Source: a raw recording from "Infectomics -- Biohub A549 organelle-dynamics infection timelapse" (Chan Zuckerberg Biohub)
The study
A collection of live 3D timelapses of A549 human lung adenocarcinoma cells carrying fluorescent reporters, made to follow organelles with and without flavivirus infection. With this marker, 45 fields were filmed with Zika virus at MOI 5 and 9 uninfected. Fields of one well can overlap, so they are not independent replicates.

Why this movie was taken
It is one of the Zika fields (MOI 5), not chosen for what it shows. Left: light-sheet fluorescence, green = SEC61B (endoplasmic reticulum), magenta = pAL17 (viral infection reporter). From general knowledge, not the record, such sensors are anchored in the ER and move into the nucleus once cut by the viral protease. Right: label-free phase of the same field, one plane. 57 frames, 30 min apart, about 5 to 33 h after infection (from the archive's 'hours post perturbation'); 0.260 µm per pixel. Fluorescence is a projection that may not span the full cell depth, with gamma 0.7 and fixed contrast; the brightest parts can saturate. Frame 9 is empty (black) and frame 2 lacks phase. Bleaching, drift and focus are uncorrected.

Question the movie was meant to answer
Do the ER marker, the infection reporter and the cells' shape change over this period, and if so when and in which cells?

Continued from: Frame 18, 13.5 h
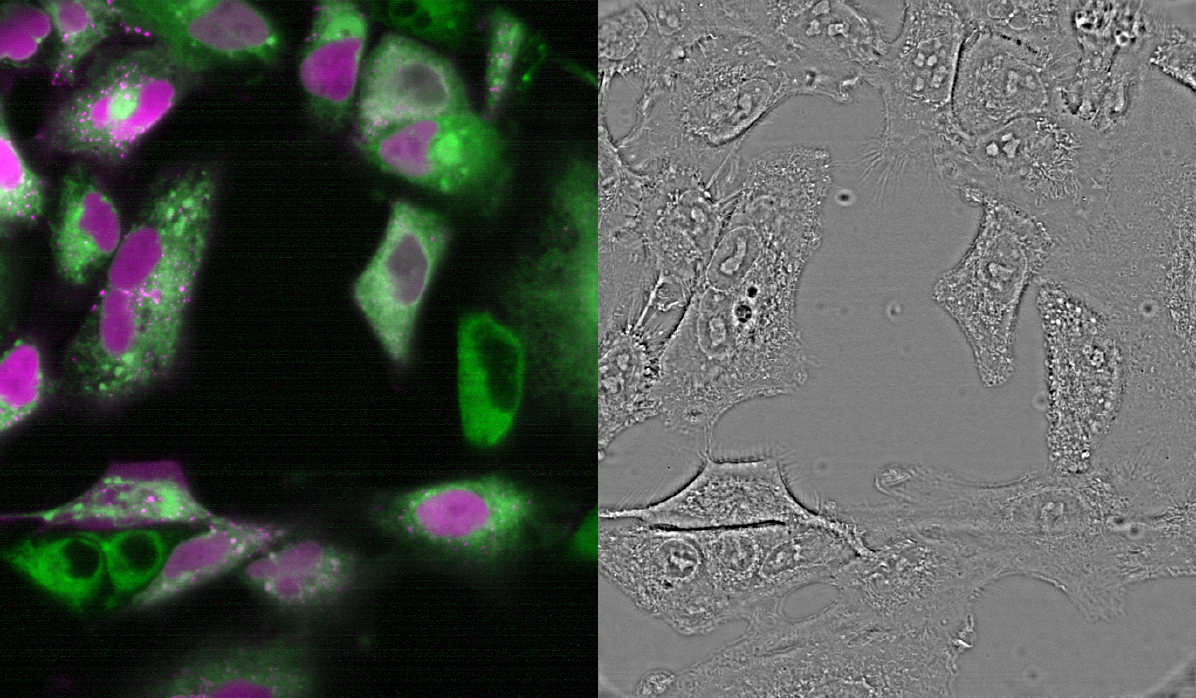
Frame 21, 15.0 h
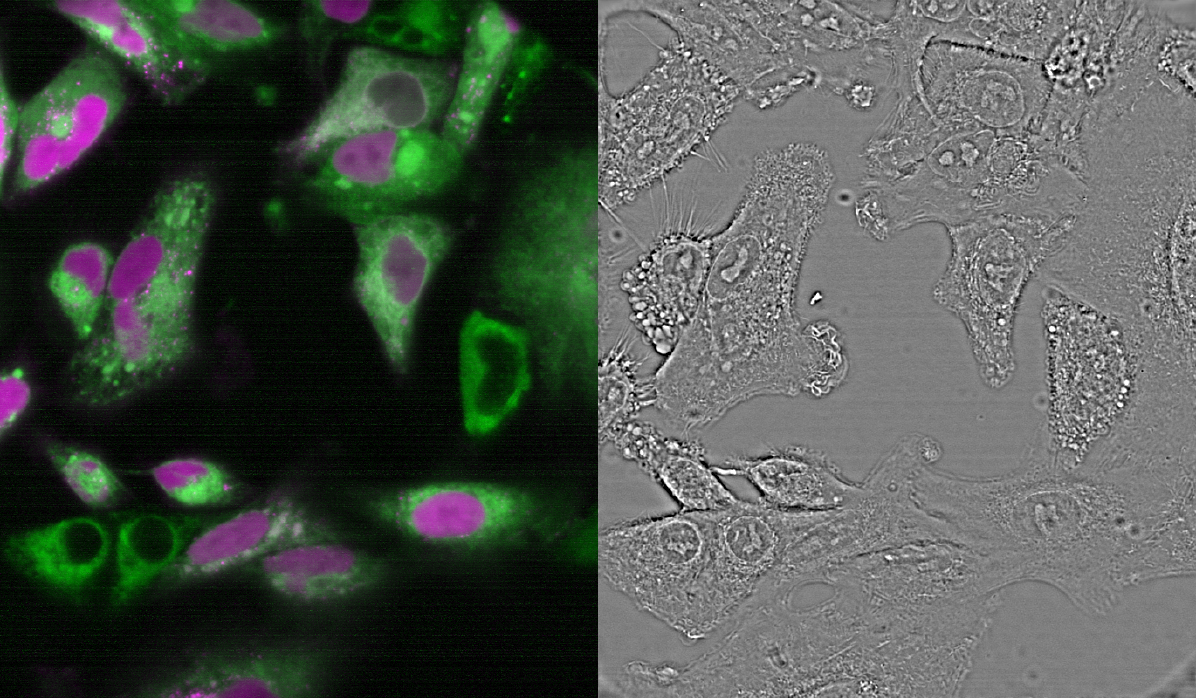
The left-hand cell above the SEC61B-only pair completes mitosis, settling the 13.5 h question in favour of nuclear-envelope breakdown over rupture. It rounds by 14 h around an ER-poor centre, becomes two cells by 14.5 h, and both respread by 15 h. Both daughters recover nuclear pAL17, more strongly in the right one; because a mobile sensor pool is re-imported after division, this does not prove new cleavage. In the earlier pair of daughters, the lobed nucleus smooths into an oval as its cell spreads.

The two-nucleus cell's small left neighbour contracts onto retraction fibres. Its ER compacts beside an indented nucleus, and round refractile bodies collect at its margin, probably blebs or vacuoles. Early viral injury is possible, but the blebbing cell's earlier recovery calls for caution.

The two-nucleus cell loses its pAL17 cluster at the nuclear junction again, suggesting repeated puncta transport, and starts a ruffle, while its SEC61B bodies persist. ER now overlaps part of its narrowing lower nucleus, so that nucleus's dimming need not mean sensor loss. The upper-left nucleus still wraps its ER mass. In the undivided right-hand cell of the former low pair, nuclear pAL17 reaches about eight times the cytoplasm as the cytoplasmic signal drains, which sensor leaving the ER for the nucleus would produce.

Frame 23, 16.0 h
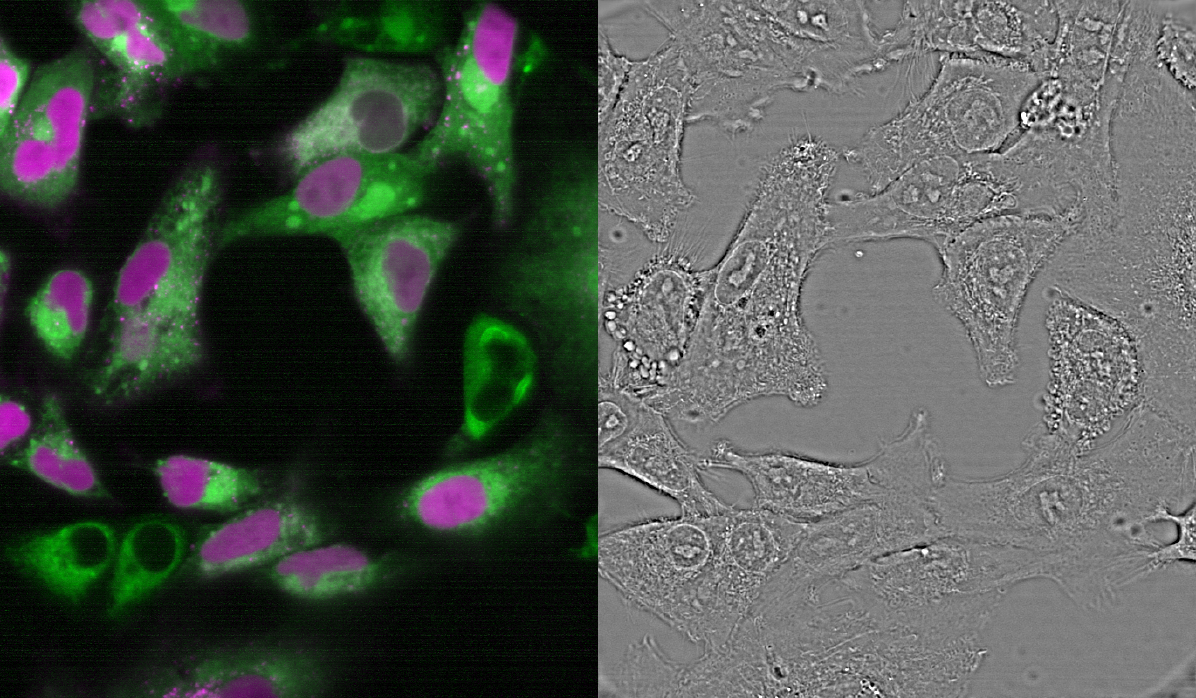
The newly divided cells are still rebuilding while their neighbours make and drop protrusions. The left of the two youngest daughters, dim at 15 h, refills its nucleus with pAL17 by 15.5 h and moves away from its sister. This catch-up fits delayed re-import of the mobile sensor pool rather than new cleavage.

In the two-nucleus cell, the ruffle retracts, and the lower nucleus fades from a defined body to a diffuse patch while the upper stays bright. Because the two nuclei share cytoplasm, protease activity alone would not readily explain this split. Nucleoli stay faintly visible in phase as the nucleus's outline blurs, which fits a nucleus tilting or slipping under ER; envelope rupture or failed import remains possible.

The upper-cluster cell with the dense SEC61B mass ruffles, then stretches a process to the two-nucleus cell, keeping its mass and a smooth oval nucleus. The contracted left neighbour has not recovered by 16 h: its refractile bodies and ER-indented nucleus persist. The upper-left nucleus stays wrapped around ER even as its cell spreads, so tension alone explains it less well. The two-nucleus cell's upper nucleus now holds about three times its cytoplasm's pAL17, a sustained enrichment it never reset by dividing.

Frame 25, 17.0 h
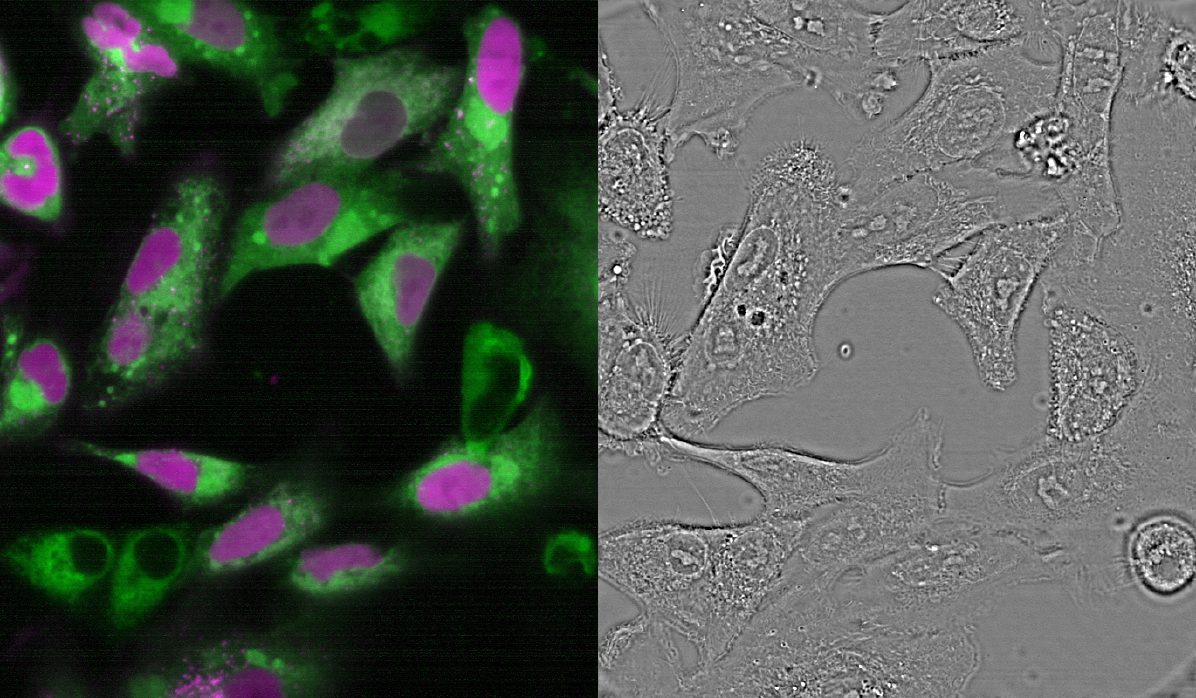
The two-nucleus cell restores much of its dim lower nucleus: pAL17 regains a defined oval at 16.5 h and stays there at 17 h, though still mixed with ER signal. Recovery within half an hour fits the nucleus moving back out from under ER, or envelope repair and re-import; lasting import failure now looks unlikely. Its SEC61B bodies persist.

The contracted left neighbour recovers partly: it loses its refractile bodies by 16.5 h and then migrates downward on retraction fibres. Its ER mass still indents the nucleus. The upper-left cell also contracts, and its nucleus curls almost into a ring around an ER-rich pocket holding a pAL17 spot. That suggests a persistent centrosomal or viral membrane cluster, with contraction tightening the fold.

A SEC61B-only cell at the right edge goes from a branched shape to a sphere by 16.5 h, its ER later surrounding a darker centre; mitotic rounding is likely, but detachment is possible. Nuclear pAL17 stays several-fold above cytoplasm in the undivided cells, with little further change this hour except in the two-nucleus cell's right-hand neighbour, where loss of cytoplasmic signal lifts the excess from about four- to fivefold.

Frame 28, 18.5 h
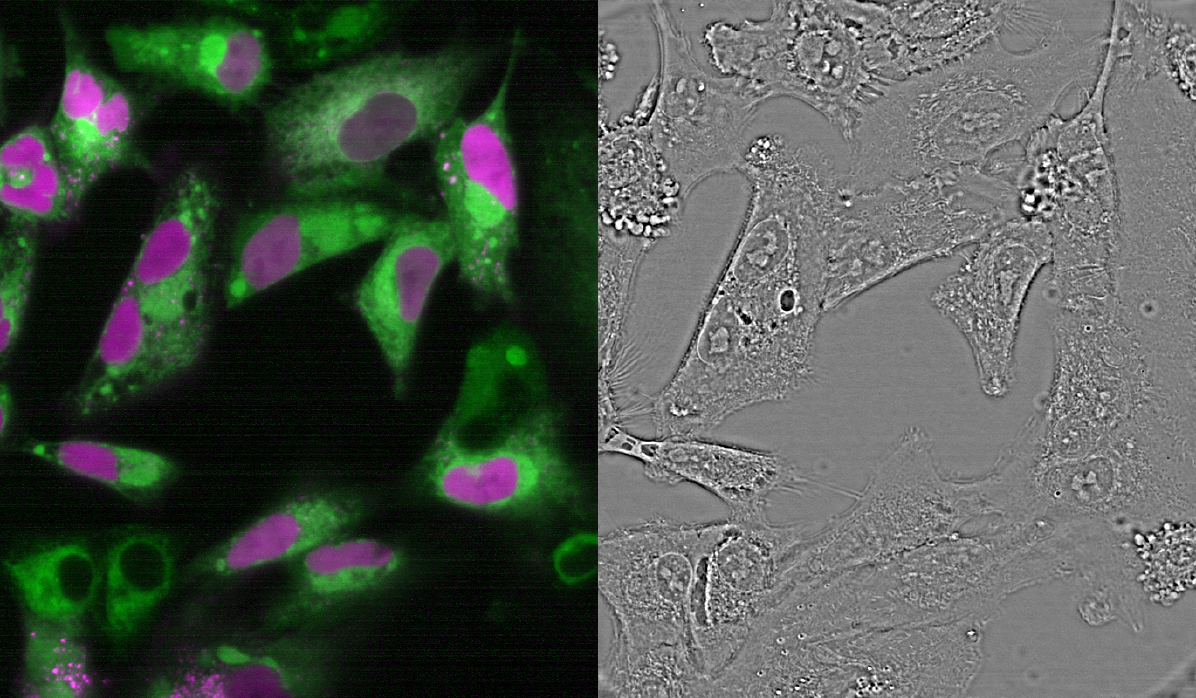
Several cells now gather ER into a compact mass beside the nucleus, the strongest sign yet of sustained remodelling. The upper-left ring-shaped nucleus becomes deeply lobed around its SEC61B-rich pocket, while small blebs crowd the cell margin. Its neighbour condenses an ER mass by 18 h between nuclear lobes, and the cell at the top builds a similar mass against an otherwise oval nucleus. Below the SEC61B-only cell on the right, another nucleus goes from oval to kidney-shaped around dense ER. Flaviviruses are known to gather host ER into perinuclear replication compartments by clustering and merging ER patches (PMC10754076). Uninfected fields filmed alongside lack such compact masses, which makes reporter overload alone unlikely, though centrosomal clustering may contribute.

The two-nucleus cell fully restores pAL17 in its lower nucleus by 18 h, consistent with less ER overlap or with repair and re-import. One vacuole enlarges, and its SEC61B bodies persist. Its small left neighbour leaves the field at the left.

The rounded right-edge cell blebs by 18 h and intensely by 18.5 h, its ER ringing a dark centre. With no daughters visible, apoptosis gains weight over normal mitosis, although mitotic exit can bleb too. Nuclear pAL17 remains high in undivided cells, about eightfold over cytoplasm in the kidney-shaped nucleus.

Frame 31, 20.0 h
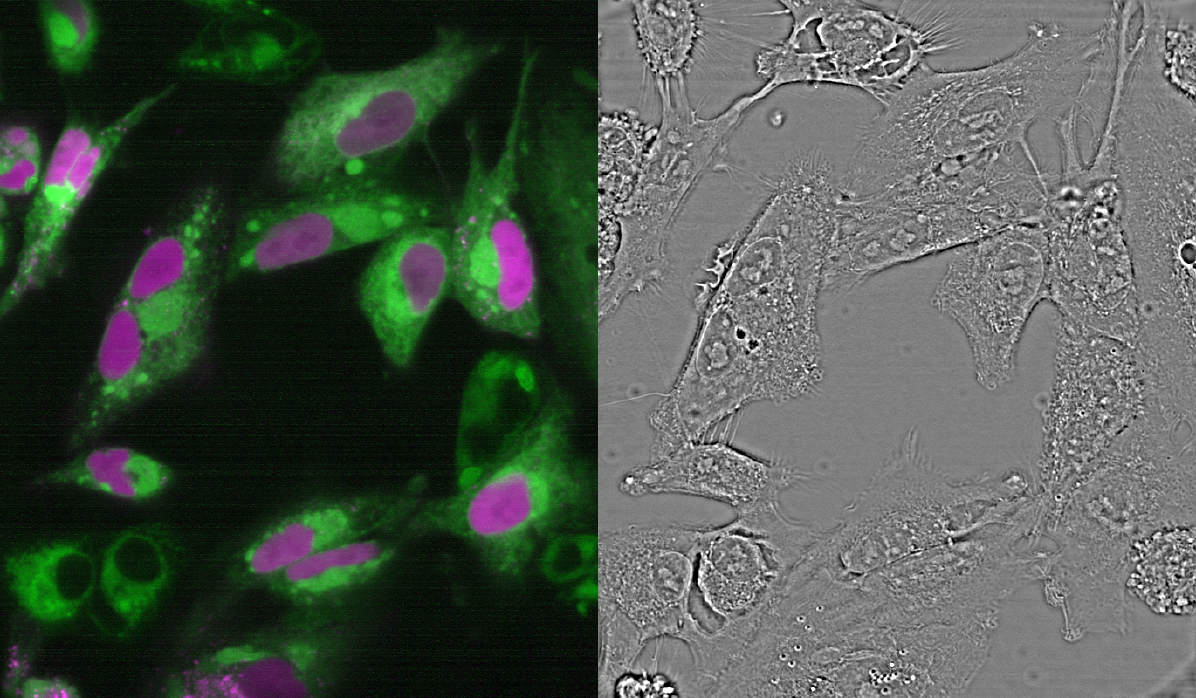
ER gathering beside the nucleus continues and now survives shape change. In the two-nucleus cell, a diffuse SEC61B patch between the nuclei condenses by 19.5 h into a rounded mass that persists at 20 h, while its large vacuole shrinks and its peripheral SEC61B bodies remain. Peripheral ER clusters alongside a perinuclear mass match the way flavivirus replication compartments assemble in other cells (PMC10754076). The bright upper-left cell stretches into a long spindle, squeezing its nuclear lobes lengthwise, yet keeps a dense ER mass at their base. The surviving right-hand daughter of the 14.5 h division goes from an oval to a deeply notched nucleus around its ER.

The kidney-shaped nucleus on the right re-rounds by 19 h although ER stays bright beside it, so that deformation was reversible.

A sensor-positive cell at the lower-left edge, filled with pAL17 puncta, breaks into blebs at 19.5 h and is a refractile cluster by 20 h, probably the first clear death among sensor-positive cells. The rounded right-edge cell is still blebbing without daughters, further favouring death over normal mitosis.

In the two-nucleus cell, nuclear pAL17 rises to five to six times the cytoplasm as the ER mass forms, while nuclear area stays steady, so the two changes overlap but the nuclear gain began hours earlier.

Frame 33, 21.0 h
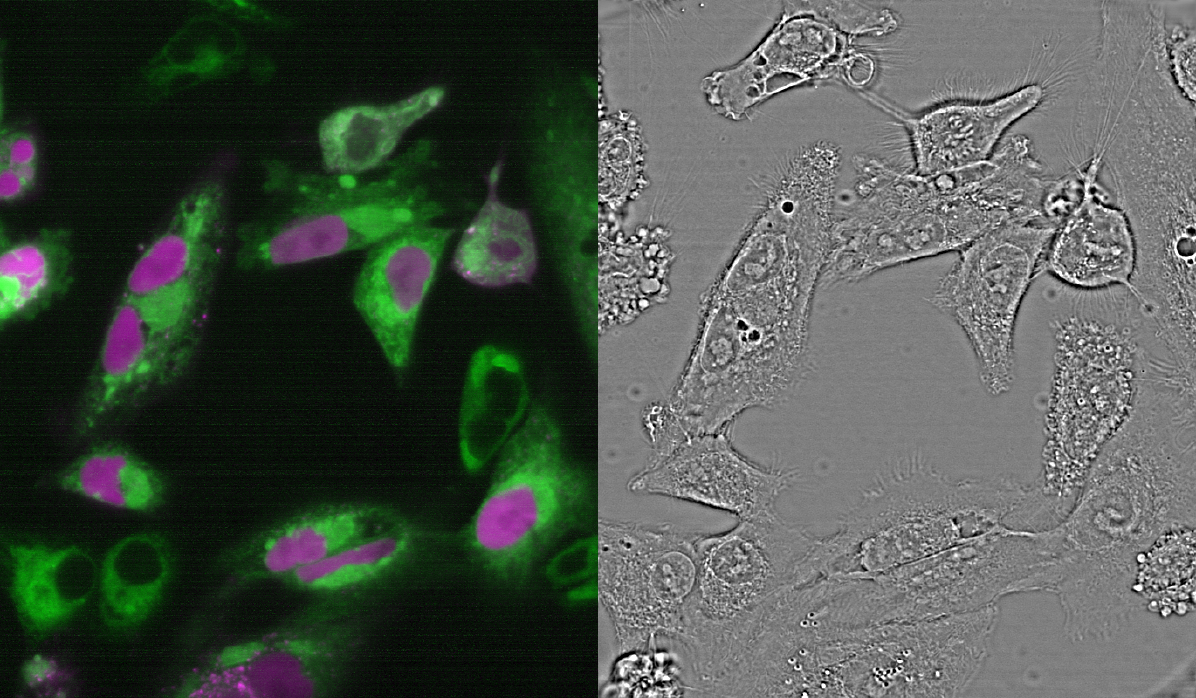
Two upper-cluster cells lose nuclear pAL17 as they contract, probably entering mitosis. In the tapered right-hand cell, the bright nucleus disappears by 20.5 h and sensor spreads to the margin while the dense SEC61B mass remains; by 21 h the cell is rounder, the mass has dispersed and an ER-poor centre remains. The large upper cell follows by 21 h, drawing in onto retraction fibres around a dark centre. Nuclear-envelope breakdown fits the earlier divisions, but rupture under contraction remains possible until daughters appear. If these are mitoses, this loss is the reverse of protease-driven import, and some ER masses can disassemble.

The bright upper-left spindle collapses only after 20.5 h into a rounded, heavily blebbing cell, yet keeps its ER mass and cleft nucleus. Its neighbour's lobed nucleus resolves into two compact bodies, suggesting deep lobing or apoptotic fragmentation. Viral injury is plausible; these may also be transient. The broken-up cell at the lower-left edge shrinks to a remnant, confirming its death.

The two-nucleus cell retains its central ER mass, and its nuclei hold pAL17 at about five times the cytoplasm without further change this hour.

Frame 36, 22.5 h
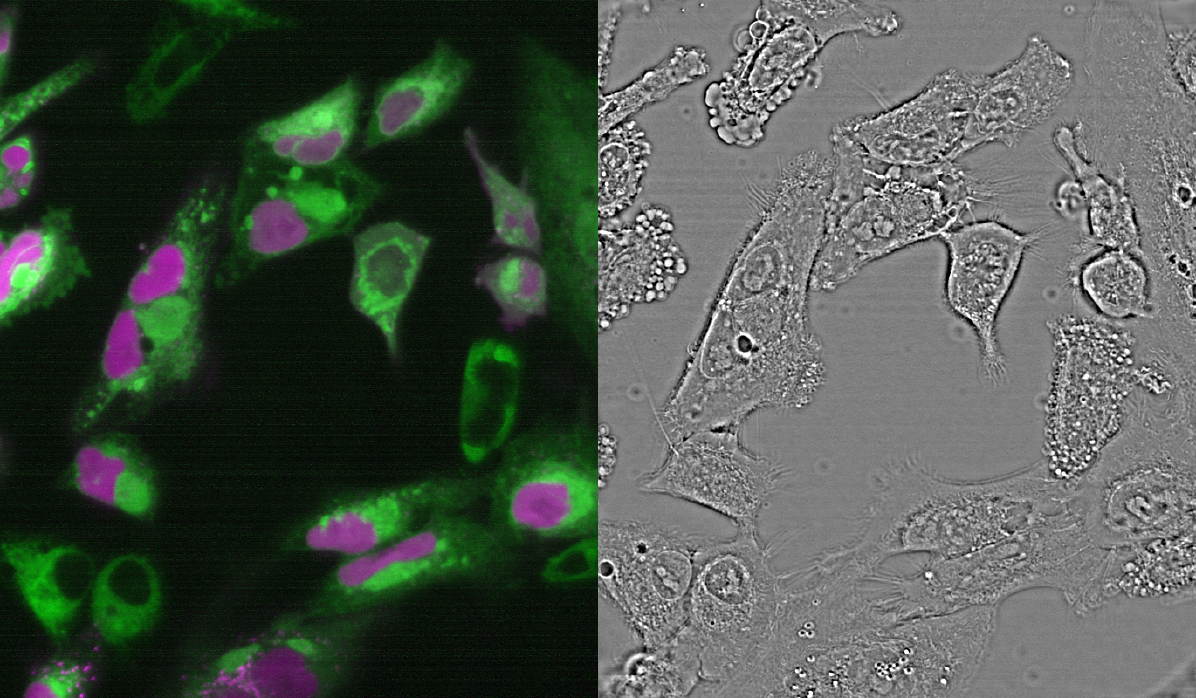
Both contracting upper-cluster cells complete mitosis, so the 21 h nuclear pAL17 losses were envelope breakdown rather than rupture. The upper cell has split by 21.5 h and its daughters refill their nuclei by 22 h; the right-hand cell stays round until 22 h, then yields two daughters by 22.5 h. The once-small triangular cell in mid-field, which has not divided until now, keeps a bright nucleus until 22 h. It then abruptly loses it by 22.5 h as sensor spreads and SEC61B outlines an ER-poor centre, probably a third mitotic entry. At least some of these cells still cycle, and re-import again confounds cleavage.

One new daughter already has an indented nucleus beside bright ER, showing that this shape can follow division directly. In the adjacent interphase cell, however, the dense mass and round SEC61B bodies persist through reshaping, as does the two-nucleus cell's mass.

The upper-left cell still blebs. The right-edge rounded cell elongates by 22.5 h with smaller blebs, which weakens the case for its death. In the triangular cell, nuclear pAL17 had climbed to about five times the cytoplasm by 22 h, so sensor release, if that is the cause, does not block entry into mitosis.

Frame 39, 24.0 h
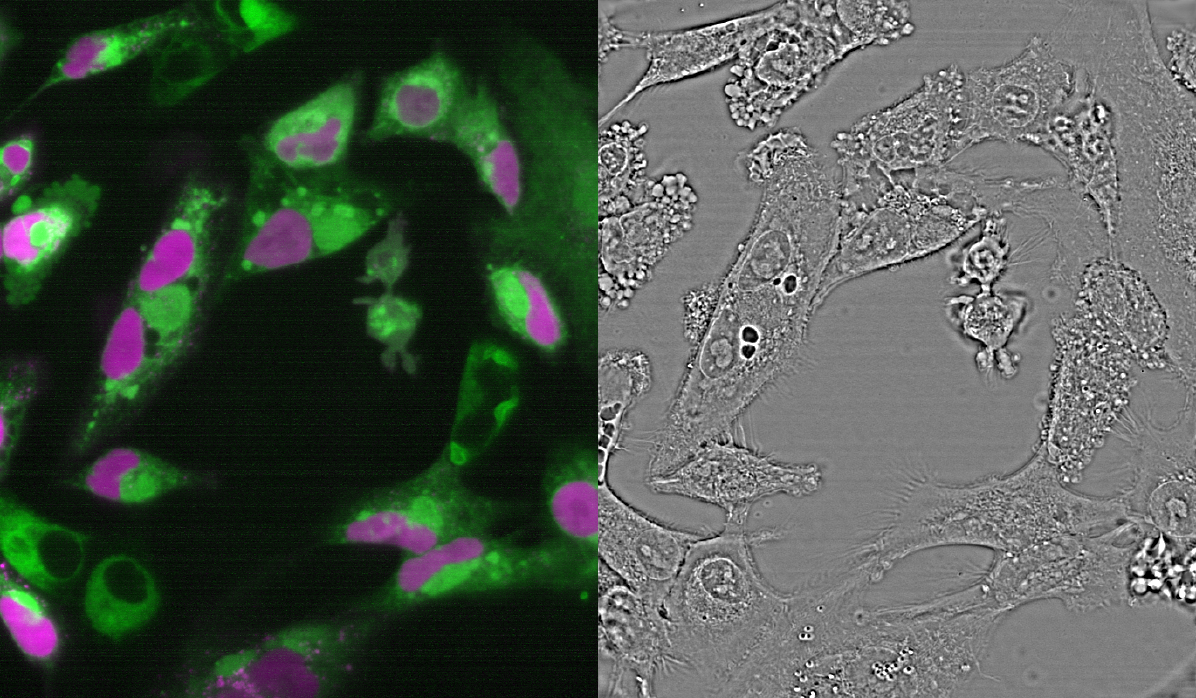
The third mitosis completes: the former triangular cell, which lost its nuclear pAL17, stays spherical at 23 and 23.5 h, with SEC61B in irregular clumps, then yields two unequal, blebbing cells joined by a narrow bridge at 24 h. Neither has clearly refilled its nucleus, fitting re-import lagging division, though an abnormal exit remains possible.

The right-hand daughters regain nuclear pAL17 by 23 h, and the lower one packs ER into a dense mass beside a curved nucleus. Its parent's mass had dispersed in mitosis, so the mass can be rebuilt within about half an hour. Centrosomal re-clustering or regathering of surviving viral membrane would both suffice. By 23.5 h this daughter's nucleus holds over ten times its cytoplasm's pAL17, so most sensor visible in it has re-entered the nucleus.

The SEC61B-only cell below condenses ER into marginal patches, one ring-like, so such bodies do not require visible sensor. The right-edge cell that had elongated collapses into refractile bodies and loses visible SEC61B, shifting the balance back toward death, though it may have left the imaged depth.

The two-nucleus cell gains vacuoles but keeps its ER mass, and its nuclear pAL17 excess reaches about sevenfold.

